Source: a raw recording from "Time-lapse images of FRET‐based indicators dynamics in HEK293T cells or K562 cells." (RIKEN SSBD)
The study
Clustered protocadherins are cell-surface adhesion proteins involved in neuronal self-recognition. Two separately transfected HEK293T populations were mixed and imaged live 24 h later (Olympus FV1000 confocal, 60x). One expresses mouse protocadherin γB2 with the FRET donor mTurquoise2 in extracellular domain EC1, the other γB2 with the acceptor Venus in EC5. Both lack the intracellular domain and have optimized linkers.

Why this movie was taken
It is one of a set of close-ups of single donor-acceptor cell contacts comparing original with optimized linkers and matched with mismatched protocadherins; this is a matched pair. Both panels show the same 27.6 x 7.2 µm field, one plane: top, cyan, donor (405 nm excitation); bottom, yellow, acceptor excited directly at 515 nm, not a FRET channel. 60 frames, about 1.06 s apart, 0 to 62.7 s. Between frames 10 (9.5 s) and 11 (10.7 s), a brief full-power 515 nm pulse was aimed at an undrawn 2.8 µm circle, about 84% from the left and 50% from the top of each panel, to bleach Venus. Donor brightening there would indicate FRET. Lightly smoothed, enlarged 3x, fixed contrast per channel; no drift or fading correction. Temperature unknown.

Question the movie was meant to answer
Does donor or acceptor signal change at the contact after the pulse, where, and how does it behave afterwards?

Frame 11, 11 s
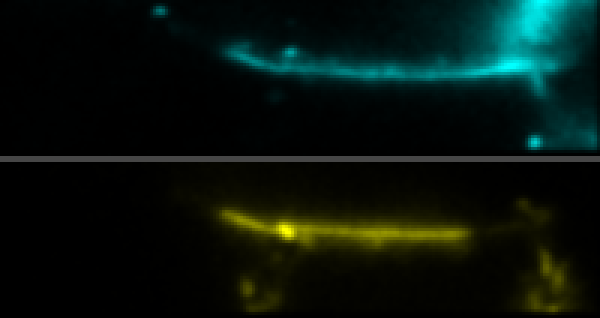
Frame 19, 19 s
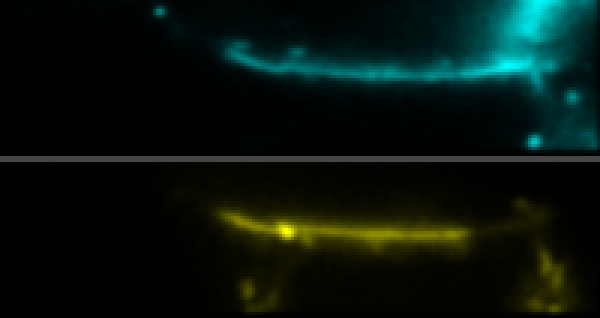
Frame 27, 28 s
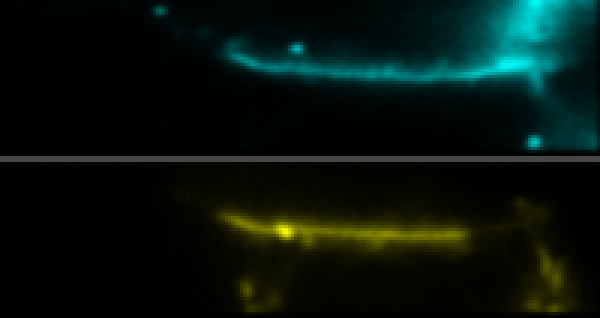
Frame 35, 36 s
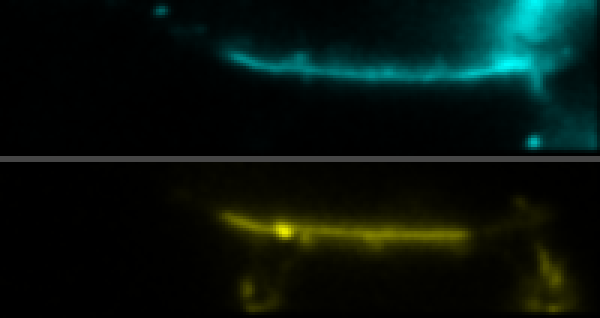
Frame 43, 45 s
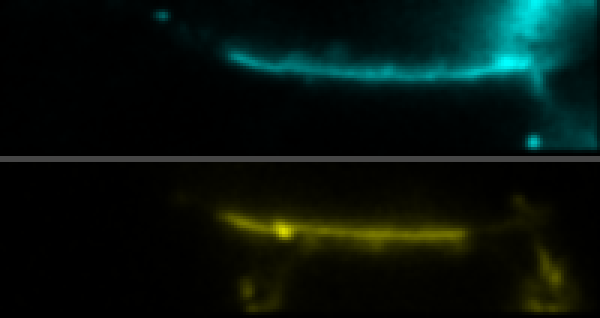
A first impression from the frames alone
Venus-γB2 lacking its intracellular domain does not mix across the bleach edge for 52 s. Seen: the Venus edge appears within one frame, then neither advances nor visibly broadens, and the bleached stretch stays a faint trace. Established: freely diffusing membrane proteins usually blur such an edge within seconds. The missing intracellular domain makes direct anchoring through it an unlikely cause. The earlier notes report that mismatched contacts from this set also fail to refill, so trans pairing alone is not a sufficient explanation. Cis assembly, crowding between membranes, binding of heparan sulfate or other surface partners, or light-induced crosslinking by the full-power pulse remain possible. The last is not excluded in this movie.

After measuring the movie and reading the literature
Bleached protocadherin contact barely refills within a minute
After a spot of fluorescent, tail-less protocadherin γB2 was bleached at a contact between two living cells, the spot's edge stayed almost equally sharp for about 50 seconds, so the molecules there hardly moved sideways, but whether they were already fixed or were fixed by the bleaching light was not tested.

Adhesion proteins at a cell contact can slide within the membrane or be locked in place. Here γB2 carrying Venus, without its intracellular domain, was bleached in a 2.8 µm circle at one end of a contact. What locks it could not be tested: these data hold no pulse-power series, no interface mutants, no unrelated membrane protein and no usable free-membrane bleach.

The observation itself holds. After correction for about 30% imaging fade, edge width (sigma) is 0.44 µm just after the pulse and 0.47 µm at the end; the position shifts by 0.06 µm. The core goes from 0.102 to 0.117, nearly all within a few frames. A diffusion fit prefers zero, and mixing injected into the same profiles was detected. A protein as mobile as LI-cadherin in HEK293 contacts would bring the band beside the edge to 0.45; it is 0.17. Slow motion up to about 1e-3 µm²/s remains possible.

Counting this movie, 4 of 4 movies with a usable edge fit show very slow spreading. One of these, which drifts, allows about 2e-3 µm²/s. In a fifth the core is flat but the edges are disturbed, and a sixth could not be measured. Against perfect immobility, one matched core rises by about 5%, and one edge of the drifting contact widens by 0.07 µm. One of one measurable mismatched contacts, with no donor brightening, also stays sharp. So pairing with the labelled partner is not necessary there; one contact cannot carry more.

The cause is inferred. Direct anchoring through the missing domain is out. γB4 lacking this domain forms an ordered zigzag between HEK293 cells, so a dense ectodomain assembly is my preferred reading, about 50%. Crowding or other partners, about 25%, and damage by the full-power pulse, about 20%, remain. Evidence against damage is weak: dim Venus near the circle gains raw counts in 5 of 6 movies, but clearly in only one, and falls in the sixth. The Venus pattern away from the circle is firmly stable in only 1 of 5 movies tested.

Single-plane imaging and averaging could blur an edge but not keep it sharp.

The source paper used the bleach for FRET; its Fig. 2d caption implies Venus traces without mobility analysis. Nearest opened work is the γB4 zigzag (PMC11830823) and LI-cadherin FRAP (PMC3478510). Immobile cadherins are known, but tail-less E-cadherin lost its specific immobile fraction. What is left as new is a limit on motion at a tail-less clustered protocadherin contact, a new case of a known kind.

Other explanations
1. Light-induced crosslinking by the full-power pulse, about 20%. For: 100% of the 515 nm line in tornado scan; a crosslinked patch would keep its edge. Against, weakly: dim Venus near the circle gains raw counts between frames 11-12 and 51-60 in 5 of 6 movies (190415_04 4.86 to 6.39, main 4.77 to 5.26, 190417_06 7.40 to 8.06, 190415_05 3.82 to 4.08, 190417_07 6.02 to 6.33) but loses in 190417_10 (5.31 to 5.01). Only 190415_04 gains much, and the pool may be intracellular or out of focus. Not excluded.
2. Crowding, narrow apposition or other surface partners without a lattice, about 25%. For: the one measurable mismatched contact also stays sharp. Against: LI-cadherin trapped at HEK293 contacts still moves at 0.124 µm²/s (PMC3478510).
3. No unbleached supply, under 5%: bright contact adjoins the edge.
4. Drift, fade correction, display scaling or repeated frames, under 3% for the sharp step, which is already visible in the raw profile; they could account for the small residual changes.
5. Dead or fixed cells, under 2%: donor puncta move in the supplied sheets.
Projection and averaging: single plane, no z-projection. Summing across the contact and averaging 3-12 frames can blur an edge but not keep one sharp. Smoothing and optics set a width floor, so very small broadening could be hidden. Clipping before the pulse (up to 13.5% of contact pixels in 190417_10, 16.9% in 190417_06) distorts relative levels.

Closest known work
Nearest by system: PMC11830823 (opened, passages): γB4 without its intracellular domain forms an ordered zigzag at HEK293 contacts. Same tail-less design and cell type; different isoform, fixed or frozen cells. No FRAP in the passages shown, but these were incomplete, so its absence from the whole paper is not established.
Nearest by method: PMC3478510 (opened, passages): LI-cadherin FRAP in HEK293 contacts, D 0.124 µm²/s inside and 0.42 outside, full redistribution. Opposite outcome. It cites up to 90% immobile E-cadherin in mature plaques.
PMC4728362 (opened, passages): deleting the E-cadherin tail cut the immobile fraction to that of a non-binding mutant. Opposite outcome for a tail-less form.
PMC8593154 (source, opened): same assay, used for FRET only.
PMC8901172 (opened, passages): cis and trans affinities, no cell mobility in the passages shown.
PMC3847041: abstract only. PMC10544333, PMC4660814 (opened, word search): no FRAP terms.
Left as new: a numerical limit on lateral motion at a tail-less clustered protocadherin contact, in 4 movies.

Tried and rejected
- Mobile-fraction fit: failed its own injection test.
- Donor step as a mobility test: mirrors the acceptor. Its gain decays (main 1.25 to 1.15, 190417_10 1.54 to 1.32, 190415_05 1.22 to 1.09, 190417_07 1.43 to 1.15); unequal donor fading could do this, and loss or exchange of donor was not excluded.
- Free-membrane control, left arm of 190417_07: fitted width wanders 0.60-0.78 µm and the edge lies at the kink where the contact ends; inconclusive.
- Fade-corrected refilling of dim areas (main 0.45 to 0.63): inflated by the correction, replaced by raw counts.
- 190415_05: left-edge sigma rises 0.40 to 0.47 µm, right edge stays 0.38 to 0.37; cell drifts about 7 px.
- 190417_10: sigma 0.47 to 0.50 µm, core 0.134 to 0.195 (0.107 to 0.153 after haze subtraction); slow exchange of about 5% not excluded.
- 190415_04: core 0.107 to 0.145, but 0.079 to 0.086 after haze subtraction.
- 190417_07: right-edge sigma rises 0.51 to 0.65 µm with SE up to 0.11 (left 0.40 throughout) in a moving cell.
- 190417_06: edge fits unusable.

